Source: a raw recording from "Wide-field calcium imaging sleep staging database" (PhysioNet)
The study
The database holds GCaMP recordings of the dorsal cortex of 12 mice at 16.81 Hz, divided into 10 s epochs that the authors scored as wake, NREM sleep, REM sleep or artefact. It is a collection for sleep staging; this is one recording of many and may be uneventful.

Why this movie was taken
It is a sample from mouse Ms6, live, with no stimulus or treatment stated. Whoever prepared the file chose this minute to include a change of scored state if there was one. Authors' scores: 0-10 s NREM; 10-30 s awake; 30-60 s NREM. A single grey-scale view shows the whole dorsal cortex, front apparently up; outside the brain is black. Grey level reports the processed GCaMP (calcium) signal: mid-grey is baseline, white +1.4%, black -1.4%, with one contrast throughout. Single cells are not resolved. The whole-brain mean appears to have been removed, so activity shared by all regions is hidden and regions can look opposed. There are 504 frames over 0-60 s, each the mean of 2 (about 0.12 s apart), enlarged 4-fold; a file check found only about 252 distinct frames. Spatial scale not recorded.

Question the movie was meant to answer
How does the spatial and temporal pattern of relative cortical calcium signal behave over this minute, and does it differ between epochs scored as awake and as NREM sleep?

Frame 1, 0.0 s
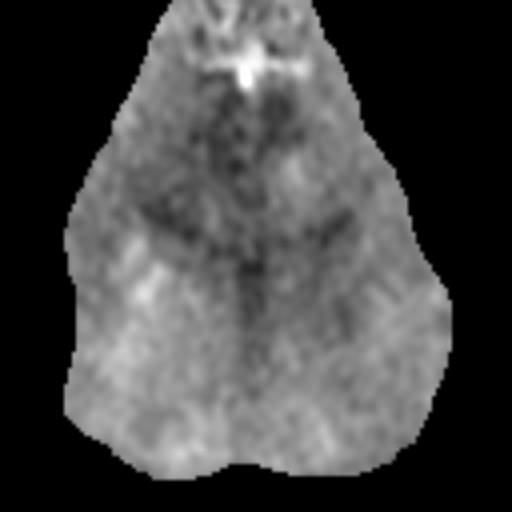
The mouse's dorsal cortex is a sheet of excitatory and inhibitory neurons, linked across the midline by callosal axons and driven by the thalamus. Motor areas lie in front, somatosensory areas laterally, and retrosplenial and visual areas behind. When neurons fire, calcium enters and GCaMP brightens, so each patch reports pooled spiking and neuropil input, smoothed by the indicator's slow decay. In other work, NREM cortex alternates between depolarised up states and silent down states, which often travel as slow waves; in wakefulness, cholinergic and noradrenergic input suppresses this alternation and activity becomes more local. The recording asks whether that difference appears as this mouse passes from NREM to wake and back. With the brain-wide mean apparently removed, only departures from the shared rhythm remain.

The cortex is now in an epoch scored NREM. Medial frontal cortex, the posterior midline and a roughly paired oblique band at mid-cortex sit below the mean, while posterolateral cortex is slightly above it, more so on the left. The two hemispheres are therefore broadly but imperfectly matched, perhaps at one phase of a slow wave, though one frame cannot show propagation. The intense cross at the frontal pole follows the likely venous confluence beside the olfactory bulbs, so blood or movement probably contributes more than neuronal firing.

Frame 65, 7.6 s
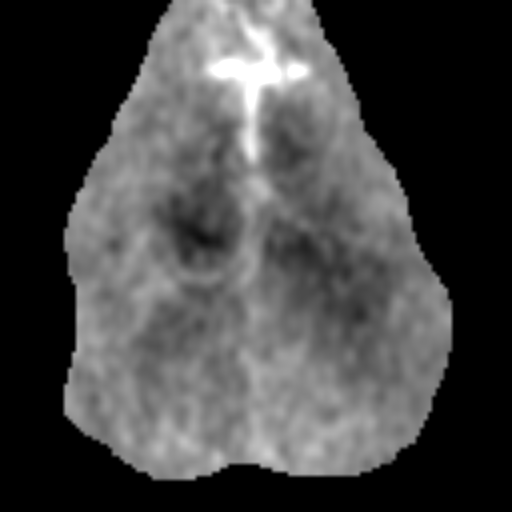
While still in the epoch scored NREM, the cortex keeps shifting its regional balance, with its largest swing at 4.4 s. Until about 6 s frontal and medial motor areas mostly sit below posterior cortex. The right anterolateral region rises near 2.5 s; by 4.4 s frontal cortex is deeply low on both sides, more on the left, while parietal cortex is high on both sides, more on the right. Frontal groups are probably in a down state while parietal groups are in an up state. A small right parietal focus also brightens for a single frame at 0.2 s, a focal burst or an artefact.

By 7.6 s the lows have moved to a roughly paired zone in medial sensorimotor cortex, reaching further back into parietal cortex on the right. Over the same last second, the midline brightens along the course of the superior sagittal sinus, with thin, vessel-like branches. Less absorbing blood or slight brain movement fits that shape better than firing, as does the frontal confluence's brief reversal to strongly negative at 1.3 s. It might mark early arousal before the epoch scored awake, but this is a guess, and it makes the neighbouring cortical lows less certain too.

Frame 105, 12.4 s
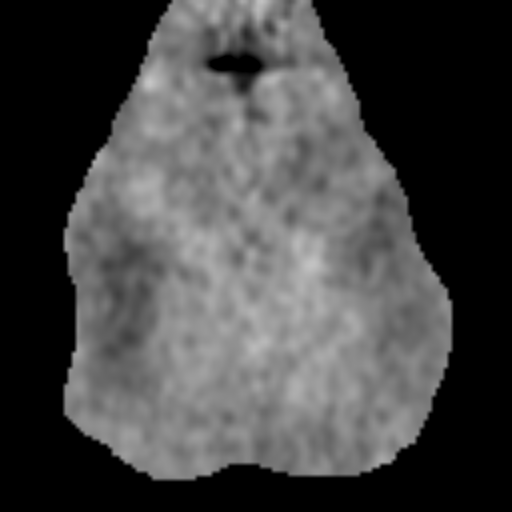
The cortex crosses into the epoch scored awake without an abrupt change at 10 s, because its balance has already begun to turn. Frontal cortex, low for most of the first 7 s, overtakes posterior cortex from about 7.5 s, and by 11 to 12 s frontal and anterolateral cortex stand well above lateral and parietal cortex on both sides. Other work found motor cortex to be the most active dorsal region in wakefulness (PMC9653484), so arousal may drive this shift; 10 s scoring does not fix the moment of waking. Regional fluctuations faster than 0.5 Hz have also shrunk since about 7.5 s, from roughly 0.16% to 0.12%, as desynchronisation would predict. A bright left frontal rim at 8.9-9.1 s suggests movement, so the left excess is less certain. By 12.4 s regional contrast has weakened, but the left lateral low persists.

The sagittal sinus stays bright in front from about 7 to 12 s. It holds blood rather than neurons, and a change this slow fits blood volume better than up and down states. Only a brief posterior darkening at 9.2 s, as paired mid-cortical bands rise, is quick enough to suggest subtraction of a rising brain-wide mean.

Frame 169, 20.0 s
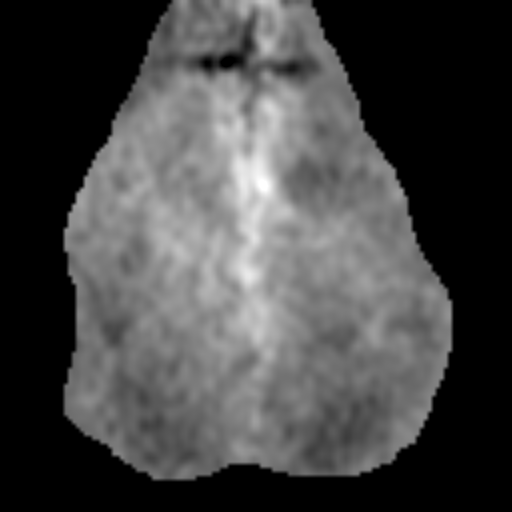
The cortex changes balance slowly through this epoch scored awake. The weak contrast at 12.4 s passes, but fluctuations faster than 0.5 Hz stay smaller than in the first NREM seconds and match less well across the midline in most areas, which fits desynchronisation. At 13.7 s parietal cortex is relatively active, more on the right; by 14.9 s it is low along with left lateral cortex and medial motor patches. Frontal and medial motor areas then rise above posterolateral cortex at 16.2 s, and contrast weakens at 17.5 s.

The sagittal sinus is dark at 13.7 s, bright at 14.9 s and dark again at 18.7 s, with side veins visible. Swings lasting seconds lie within the vasomotion range described in awake mice, although veins swing least there (PMC12361817), so blood volume explains them better than up and down states.

At 19.2 s the midline flips from dark to intensely bright within about 0.25 s as lateral and posterior cortex falls, too abrupt for slow vasomotion; movement or a sharp drop in the shared mean is possible. Medial frontal strips beside it are high from 18.7 to 19.6 s and are better candidates for neuronal activity. By 20.0 s they have weakened, leaving mainly the sinus bright, with posterior, probably visual, cortex low on both sides.

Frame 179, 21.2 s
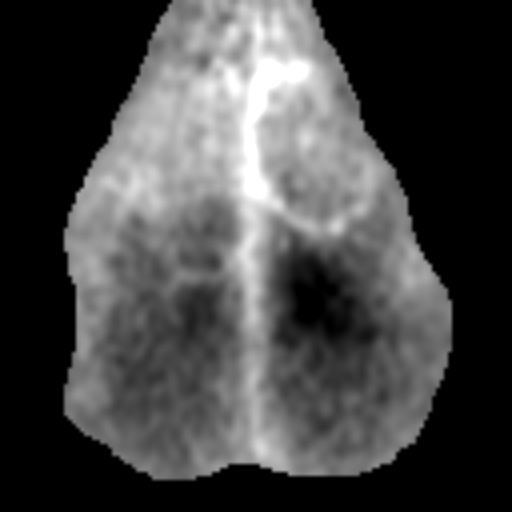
Posterior cortex drops well below frontal cortex in this epoch scored awake, most deeply in right parietal cortex with a much weaker partner on the left. The right-sided low appears by 20.9 s, eases slightly at 21.0 s, then deepens to about -1.3% by 21.2 s, while frontal and left anterolateral cortex rise above the mean. Such a fast fall probably means that right parietal neurons stop firing together, as in a local down state; wakefulness can hold such events in other work, and the fall stands out because little else here moves so quickly. The low deepens in place, so I see no clear travelling wave.

The sagittal sinus is already bright before the parietal fall, and a curved right-hand tributary emerges from 20.3 s. Vessels that brighten first and stay bright are not simply a mirror of the parietal low. Less absorbing blood is the likelier cause, although a falling shared mean would add to it and make the frontal rise partly relative.

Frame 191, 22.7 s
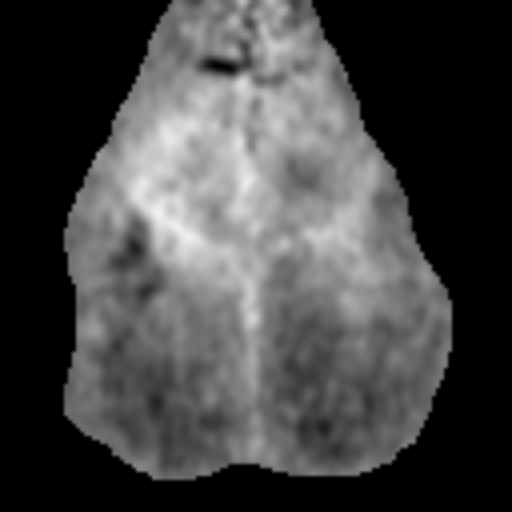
Parietal cortex loses its isolated low while the contrast between frontal and posterior cortex persists in this epoch scored awake. The deep right-sided low weakens sharply by 21.5 s, lingers to 21.9 s and is gone by 22.2 s. A small right frontal low inside the loop of the tributary also marks this period, but it was already there at 20.3-20.8 s and only lifted during the deepest parietal fall. It therefore gives no evidence that other regions later join a parietal down state; a local group or the nearby vein could cause it.

The sagittal sinus stays bright to about 22.4 s, after the parietal recovery, then fades most clearly in front. The mismatch argues for a slower vascular change rather than a readout of shared firing. A sensorimotor band then strengthens, chiefly on the left, with a weaker right partner near the earlier tributary, while left lateral, probably somatosensory, cortex drops beside it. Sensorimotor neurons may be more active again ahead of posterior cortex, where lows remain on both sides, but bands this thin that meet the midline could also follow vessels. The parietal low fades in place rather than travelling backward.

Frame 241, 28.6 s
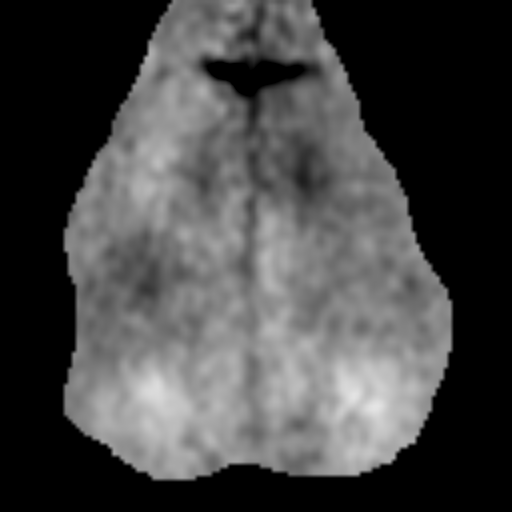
Frontal cortex stays relatively active over posterior cortex until 26.6 s, then the balance reverses within about two seconds, still in the epoch scored awake. Until then the contrast is sustained, with posterolateral cortex low for more than six seconds. From about 27.5 s the cortex starts to swing faster. Anterolateral cortex rises on both sides to a peak near 28 s, far more on the left, as posterolateral, probably visual, cortex begins to rise on both sides. By 28.6 s posterolateral cortex is high and medial motor cortex is low, more deeply on the right. Posterior neurons are probably entering an up state as the frontal advantage ends. The anterolateral peak comes before the posterior one by about half a second, but a single sequence does not establish a front-to-back wave.

The sagittal sinus stays bright, with partial fades, from 23.6 to 26.6 s and is dark by 28.6 s. Such prolonged brightness outlasts a typical down state, so slower arousal or blood-volume changes are likely. The sensorimotor bands persist as thin, paired arcs joining the midline, and veins may shape them. The left lateral and right frontal lows survive the reversal, suggesting local causes beyond the shared rhythm.

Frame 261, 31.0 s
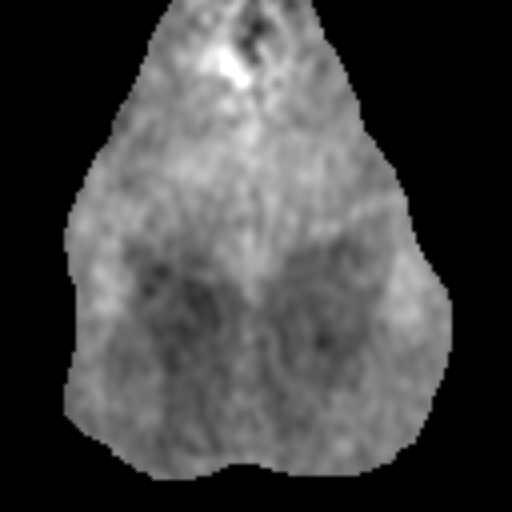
The cortex swings quickly and symmetrically as the score changes from awake to NREM at 30 s. Anterolateral cortex on both sides is high at 29.0-29.5 s while medial motor and lateral parietal cortex are low, falls below posterior cortex by 30.2 s, then rises again as paired bands by 30.7 s. By 31.0 s lateral strips, probably somatosensory, are also high, and parietal cortex holds a deep paired low. Since about 27.5 s, fluctuations faster than 0.5 Hz have been about twice as large as in the preceding wake seconds, roughly 0.24% against 0.12%, and better matched between hemispheres. Callosal and thalamic links are probably synchronising regional up and down states as sleep returns. This rhythm starts before the scored boundary, which 10 s epochs cannot place exactly. The parietal low alone resembles the one at 21.2 s, though it is more evenly paired.

At 29.5 s the venous confluence is positive and negative side by side, and at 29.9-30.2 s a sharp dark patch and then a bright rim mark the left frontal edge; movement or blood probably exaggerates that dip. The right frontal low fades and the left lateral low gains a right partner by 29.5 s, weakening my claim of local causes.

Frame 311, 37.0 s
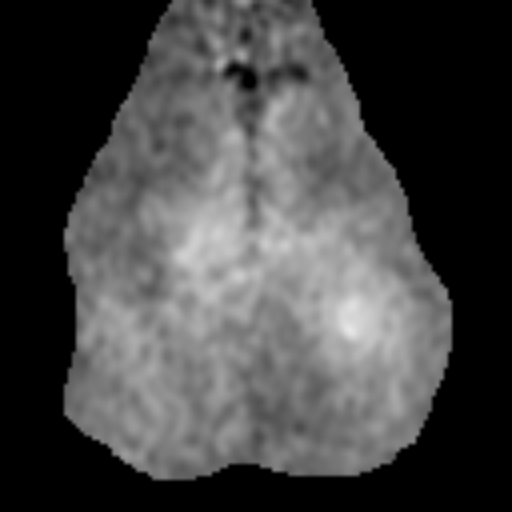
Parietal cortex repeatedly leaves and rejoins the rest of the cortex in this epoch scored NREM. Its paired low is deep at 31.1, 32.1 and 32.8 s, vanishes by 33.0 s, returns more weakly near 34 s and again, further forward and stronger on the left, at 36.0 s. Medial motor cortex meanwhile pulses on both sides about every 0.8 s to 35 s, within the delta range of NREM slow activity, and anterolateral cortex rises at several of the parietal lows. Motor and parietal groups are probably cycling through up and down states, coordinated across the midline, though each region keeps its own timing. By 37.0 s the balance has reversed: a right-sided focus peaks lateral to and slightly behind the earlier parietal low, left medial sensorimotor cortex is high, and lateral frontal cortex falls. Neighbouring rather than identical parietal neurons therefore seem to become active.

The sagittal sinus, bright to about 32.1 s, fades over the next two seconds and stays dark in front to 37.0 s, regardless of the individual parietal cycles. Local blood-volume changes explain it better than a beat-by-beat readout of shared activity.

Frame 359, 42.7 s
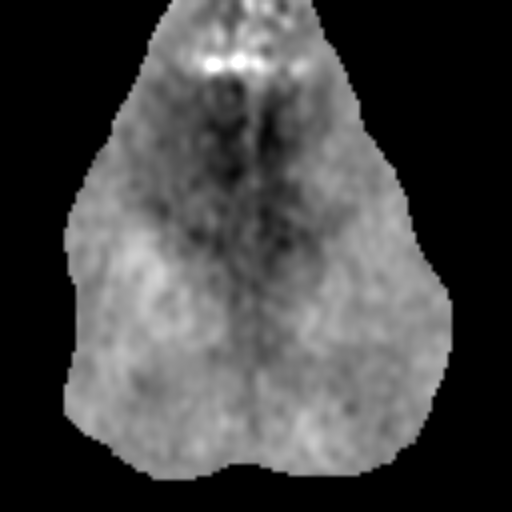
Parietal cortex pulses into strong activity several times during this epoch scored NREM, then medial frontal and motor cortex falls silent relative to the rest. The lateral right parietal high gains a weaker left partner by 37.9 s and eases by 39 s. Right parietal cortex rises again at 39.7 and 40.3 s, the second time starting as a compact focus near the middle of the region. At 41.6 s it reaches about 1.3%, with a strong left partner that peaks by 41.9 s, while anterolateral cortex drops on both sides, more on the left. Parietal groups are probably entering up states together, with the right responding more strongly. Over the whole stretch the two sides match best without delay, so the right is not a consistent leader.

By 42.7 s the parietal highs have largely gone and a deep paired low covers medial motor cortex, tapering back along the midline. The sinus runs between its halves as a brighter line, so a frontal down state explains the low better than the vessel alone. However, the venous confluence has turned intensely bright since 42.5 s, so blood or movement may deepen it. The sinus stayed dark throughout the earlier swings, supporting my doubt about using it to read shared activity.

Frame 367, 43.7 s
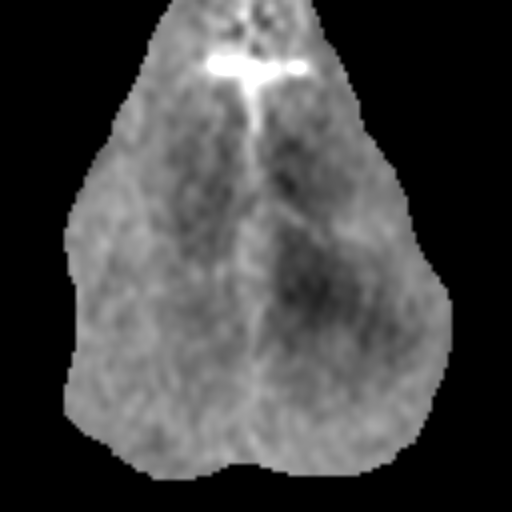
Relative silence spreads from frontal and motor cortex to right parietal cortex within a second in this epoch scored NREM. The paired motor low eases for one frame at 42.8 s, deepens again with frontal cortex at 42.9 s, and then persists on both sides. Right parietal cortex drops below the mean as frontal cortex bottoms out, and it deepens in steps to about -0.9% by 43.7 s, while the left barely falls. Frontal cortex has meanwhile recovered to near the mean. This order, frontal trough first and parietal trough about 0.7 s later, fits a slow wave whose down state spreads backward. Motor cortex stays low throughout, however, and one event on one side equally allows separate groups to fall silent in turn; in mice, slow waves run both front to back and back to front (PMC5401891).

The sagittal sinus brightens, first at the confluence and then along its length, and the right tributary stands out beside the parietal low, much as at 21.2 s in wake. A falling shared mean could contribute. However, bright and dark lines run side by side near the tributary at 43.4 s, suggesting slight movement or a blood-volume change.

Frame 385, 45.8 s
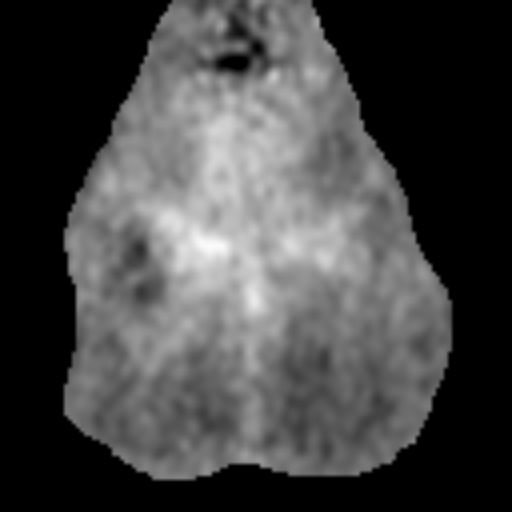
Motor cortex leaves its low and becomes active relative to posterior cortex within about a second, still in the epoch scored NREM. Right parietal cortex eases at 43.9 s, drops again at 44.3 s and falls sharply to about -0.9% for a single frame at 45.0 s, with a smaller dip at 45.4 s, while the left stays near or above the mean. Paired medial motor lows outlast the first easing, so silence did not simply move backward; this weakens my slow-wave reading at 43.7 s. By 44.7 s sensorimotor cortex is high, earlier and more strongly on the left, as posterior medial cortex falls. Frontal motor cortex then rises, and by 45.8 s the low lies further back, in probably visual and retrosplenial cortex on both sides. Anterior groups are probably firing again while right parietal, then posterior groups pass through brief down states.

The sensorimotor bands and left lateral low closely repeat those at 22.7 s in wake, so this spatial pattern alone does not separate the states. The frontal rise outlasts and is broader than the fading anterior sinus, favouring neurons, but the venous confluence flips to strongly negative, so blood or movement may contribute.

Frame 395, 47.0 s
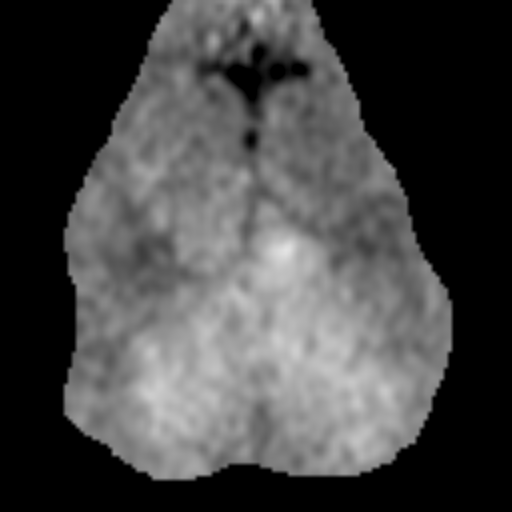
Activity shifts from frontal to posterior cortex in just over a second, still in the epoch scored NREM. The frontal advantage weakens by 46.2 s, then anterolateral cortex rises on both sides at 46.4 s, more on the left. Alongside it, a compact focus in right parietal cortex brightens by about 1% for two frames and is gone by 46.6 s; it lies at the site of the one-frame flash at 0.2 s, so a local burst or a fixed artefact is possible. Right posterolateral, probably visual, cortex rises from 46.6 s as the anterolateral high fades, and by 47.0 s posterior cortex is high on both sides, with a peak in right medial sensorimotor cortex.

This order fits an up state recruiting posterior groups about half a second after anterior ones, as NREM slow waves often do in other work. However, the parietal spot vanishes before the broad rise, which starts far back, so separate groups firing in turn fit equally well. A similar reversal at 28.6 s was scored awake, although fast swings had already begun by then.

The sinus fades steadily from 45.0 s, well before the posterior rise, and is dark by 47.0 s along with its right tributary. That slow course favours a change in blood volume, with any rising shared signal a smaller part.

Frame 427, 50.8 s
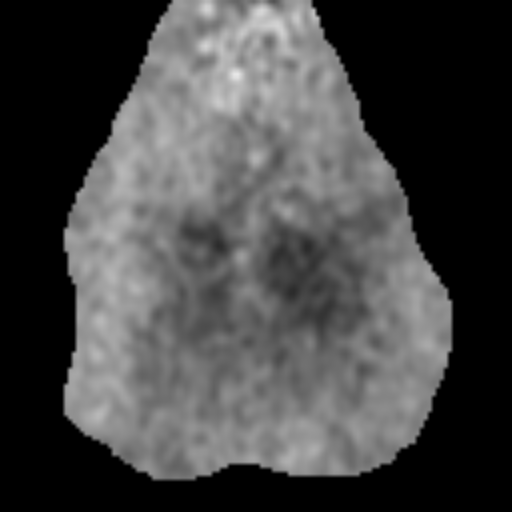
Medial motor and right parietal cortex become strongly active together by 47.6 s, then parietal cortex falls into a paired low by 50.8 s, all in epochs scored NREM. Far-posterior cortex drops back as the medial motor rise appears on both sides, so the front-to-back up state I considered at 47.0 s was not a lasting one-way sweep. The dark right tributary divides the motor and parietal highs, which may be one active zone shadowed by a vein.

Frontal and anterolateral cortex is low by 48.6 s while posterior cortex is broadly high; the right parietal high returns in pulses and outlasts its left partner to 49.5 s. Motor patches return on both sides at 50.2 s, before parietal cortex falls, more deeply on the right. Parietal groups are probably entering a down state after sustained firing, perhaps through adaptation or inhibition.

The sinus loses its darkness gradually from about 48.6 s, some two seconds before the parietal fall. A slow recovery that leads the cortex fits blood volume better than a mean that drops with the parietal low. The right-sided bias recurs in wake and NREM alike.

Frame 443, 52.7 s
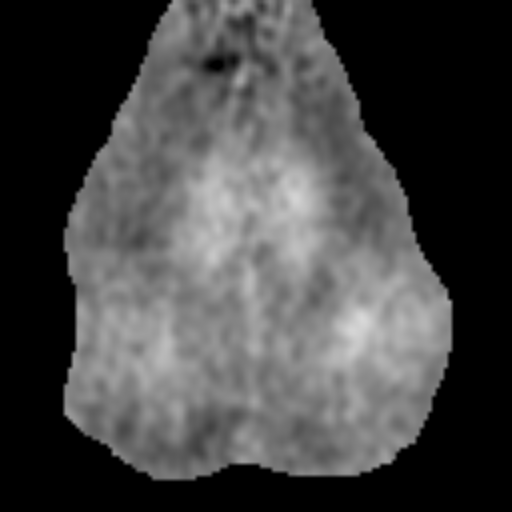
Parietal cortex falls silent at least twice within about a second in this epoch scored NREM, while motor cortex stays comparatively active. By 51.2 s compact medial motor patches peak on both sides beside a deeper, right-biased parietal low, which reaches about -1% at 51.3 s. The patches fade from 51.4 s and the low is nearly gone by 51.8 s. At 52.0-52.1 s an oblique parietal low returns on both sides behind a broad motor high; the right dips once more at 52.5 s. Such quick repeats suggest short parietal down states that motor groups do not share.

The sagittal sinus is bright from 51.2 to 52.2 s and stays bright while parietal cortex recovers at 51.8 s, so it does not follow the individual parietal cycles. It is brightest in front, where it bends into a right-hand vein, and blood volume or movement is the likelier cause.

By 52.7 s medial motor and posterolateral cortex are high on both sides, with the strongest posterior focus on the right, while anterolateral cortex is low. Separate groups are probably re-entering up states together, rather than in a front-to-back sweep.

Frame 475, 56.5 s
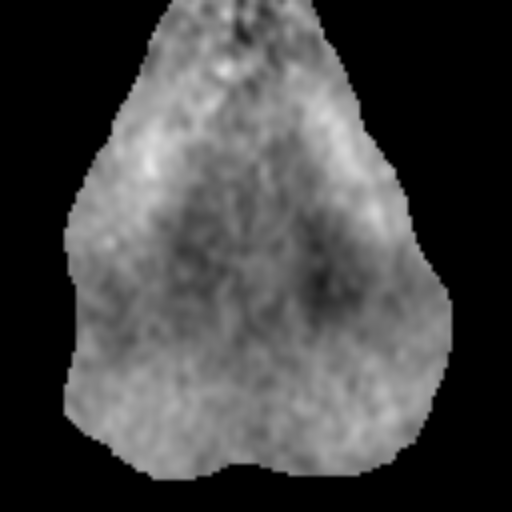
A compact right parietal group flashes, then parietal cortex cycles from low to high to low in about 2.5 s, still in an epoch scored NREM. The flash nearly saturates the scale for one frame at 53.0 s and is gone 0.12 s later, at the same site as those at 0.2 and 46.4 s. Either a fixed local group bursts repeatedly or an artefact recurs there; so abrupt a loss is fast for a GCaMP decay. Anterolateral cortex takes over from medial motor cortex by 53.3 s, and by 54.0 s parietal cortex is low on both sides, more deeply on the right. By 54.6 s posterolateral, probably visual, cortex is high on both sides while frontal cortex falls. By about 55 s the high covers parietal and medial motor cortex, far stronger on the right, as far-posterior cortex drops. Anterolateral cortex rises again by 55.9 s, and the paired parietal low returns by 56.5 s.

This posterior-then-parietal order resembles the one at 47 s, so up states may spread forward here. However, a right medial sensorimotor focus is already high at 54.6 s, so separate groups firing in turn remain possible.

The sinus darkens modestly with the posterior and parietal highs and lightens as they end, which fits shared activity or blood volume. The strongly negative venous confluence may exaggerate the frontal low.

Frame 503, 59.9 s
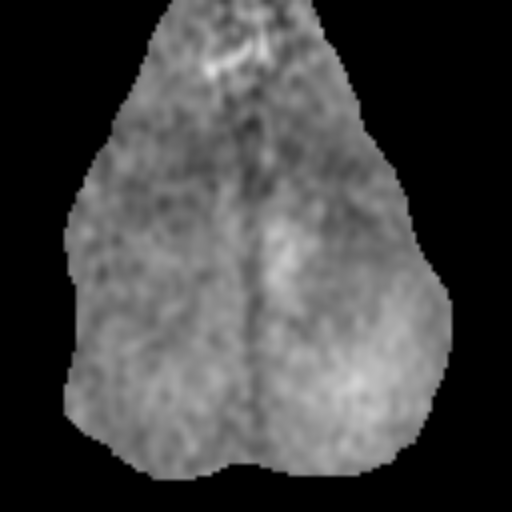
A small group in right parietal cortex appears to fire intensely as the paired low lifts, still in an epoch scored NREM. The low has weakened by 57.1 s; at 57.6 s a focus near its deepest part saturates the scale for one frame while most cortex sits near its mean. Half the brightness is lost within 0.12 s, and a weaker residue merges into a broad right-sided high. The focus lies where brief flashes occurred at 0.2, 46.4 and 53.0 s. A rebound burst after silence fits this one, but the others did not follow a clear local low, so a local irritable site or a fixed optical artefact is equally possible.

By 58.2 s medial motor and sensorimotor cortex is high on both sides. Contrast then weakens, and by 59.3 s frontal cortex is low and posterior cortex high. By 59.9 s right medial sensorimotor and posterolateral cortex dominate. The venous confluence flips positive as frontal cortex falls, so blood or movement may contribute.

Across this minute similar parietal lows and front-posterior reversals recur in both states, so single patterns do not separate wake from NREM. The dynamics do differ: from about 10 to 27.5 s fast swings are smaller and less matched across the midline, and frontal cortex is more steadily dominant, than before or after.

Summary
Excitatory and inhibitory cortical neurons, linked by thalamic and callosal axons, fire in regional groups. GCaMP reports their pooled calcium, here relative to the brain-wide mean. Throughout the minute, frontal motor, anterolateral, parietal and posterior cortex exchanged relative activity, roughly matched across the midline.

In the first NREM epoch (0-10 s), frontal and medial motor cortex was mostly low, most deeply at 4.4 s with paired parietal highs. From about 7.5 s frontal cortex overtook posterior cortex and stayed above it for most of the time scored awake, with smaller quick fluctuations; right parietal cortex fell deeply at 21.2 s. From about 27.5 s, before the scored return to NREM at 30 s, large paired swings resumed, with motor pulses about every 0.8-1.1 s. Parietal lows (31-36, 43.7, 45.0, 50.8-52, 54.0 and 56.5 s) then came between parietal or posterior highs (37.0, 39.7-41.7, 47.0 and 55 s).

These swings probably reflect groups cycling through up and down states at different times. Lasting one-way travel was not established; posterior rises tended to follow frontal ones by 0.3-0.4 s after 27.5 s, barely above chance. Slow brightness changes along the veins probably reflect blood volume or movement.

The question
The movie answers this in part. Relative calcium forms broad, often bilateral motor, anterolateral, parietal and posterior zones that rise, fall or reverse within about 0.3-2 s. Single patterns do not separate the states: parietal lows and front-posterior reversals occur in both. The dynamics do differ. Fluctuations faster than 0.5 Hz averaged about 0.12% from 10 to 27.5 s, against 0.16% in the first 7.5 s and 0.19% from 30 to 60 s, and left-right correlation was lower in wake (about 0.5 against 0.7). The swings grew 2.5 s before the scored boundary, which 10 s scores may misplace. A second recording of this mouse, passing from NREM to wake, showed the same direction of change (0.16% to 0.11%, correlation 0.7 to 0.5). Frontal dominance over posterior cortex also marked wake here (about 90% of the time, against half or less in NREM), but it lasted into NREM until 36 s and was not repeated in that recording. One mouse and removal of the mean limit the conclusion; a shared slow rhythm could differ further unseen.

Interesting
1. Parietal cortex is modulated nearly twice as strongly on the right, both low (21.2 s) and high (41.6 s). Right-sided circuits may be more excitable, but uneven indicator expression or optics could do this. I am confident of the bias, not its cause. Compare baseline fluorescence, other mice and bilateral electrodes.

2. One right parietal site flashes at 0.2, 46.4, 53.0 and 57.6 s, each for one or two frames and all in scored NREM; a related onset at 40.3 s lies slightly medial. It could be a locally bursting or irritable group, or a recurring artefact. The fixed site is certain; confidence in a neuronal origin is moderate at best, because the signal can vanish within 0.12 s. Two other recordings of this mouse show no equal flash there. Combine local field recording with two-photon imaging.

3. The anterior sagittal sinus swings over seconds, with about 95% of its variance below 0.5 Hz, and its changes often start before, or outlast, the parietal cycles they accompany. Blood absorbs light, and this sinus is a suspected source of such signals in other imaging (PMC12119086), so blood volume is more likely than a mirror of shared slow waves, except perhaps at abrupt steps (9.2 and 19.2 s). My confidence is moderate. Restore the mean and compare with haemoglobin reflectance and motion traces.

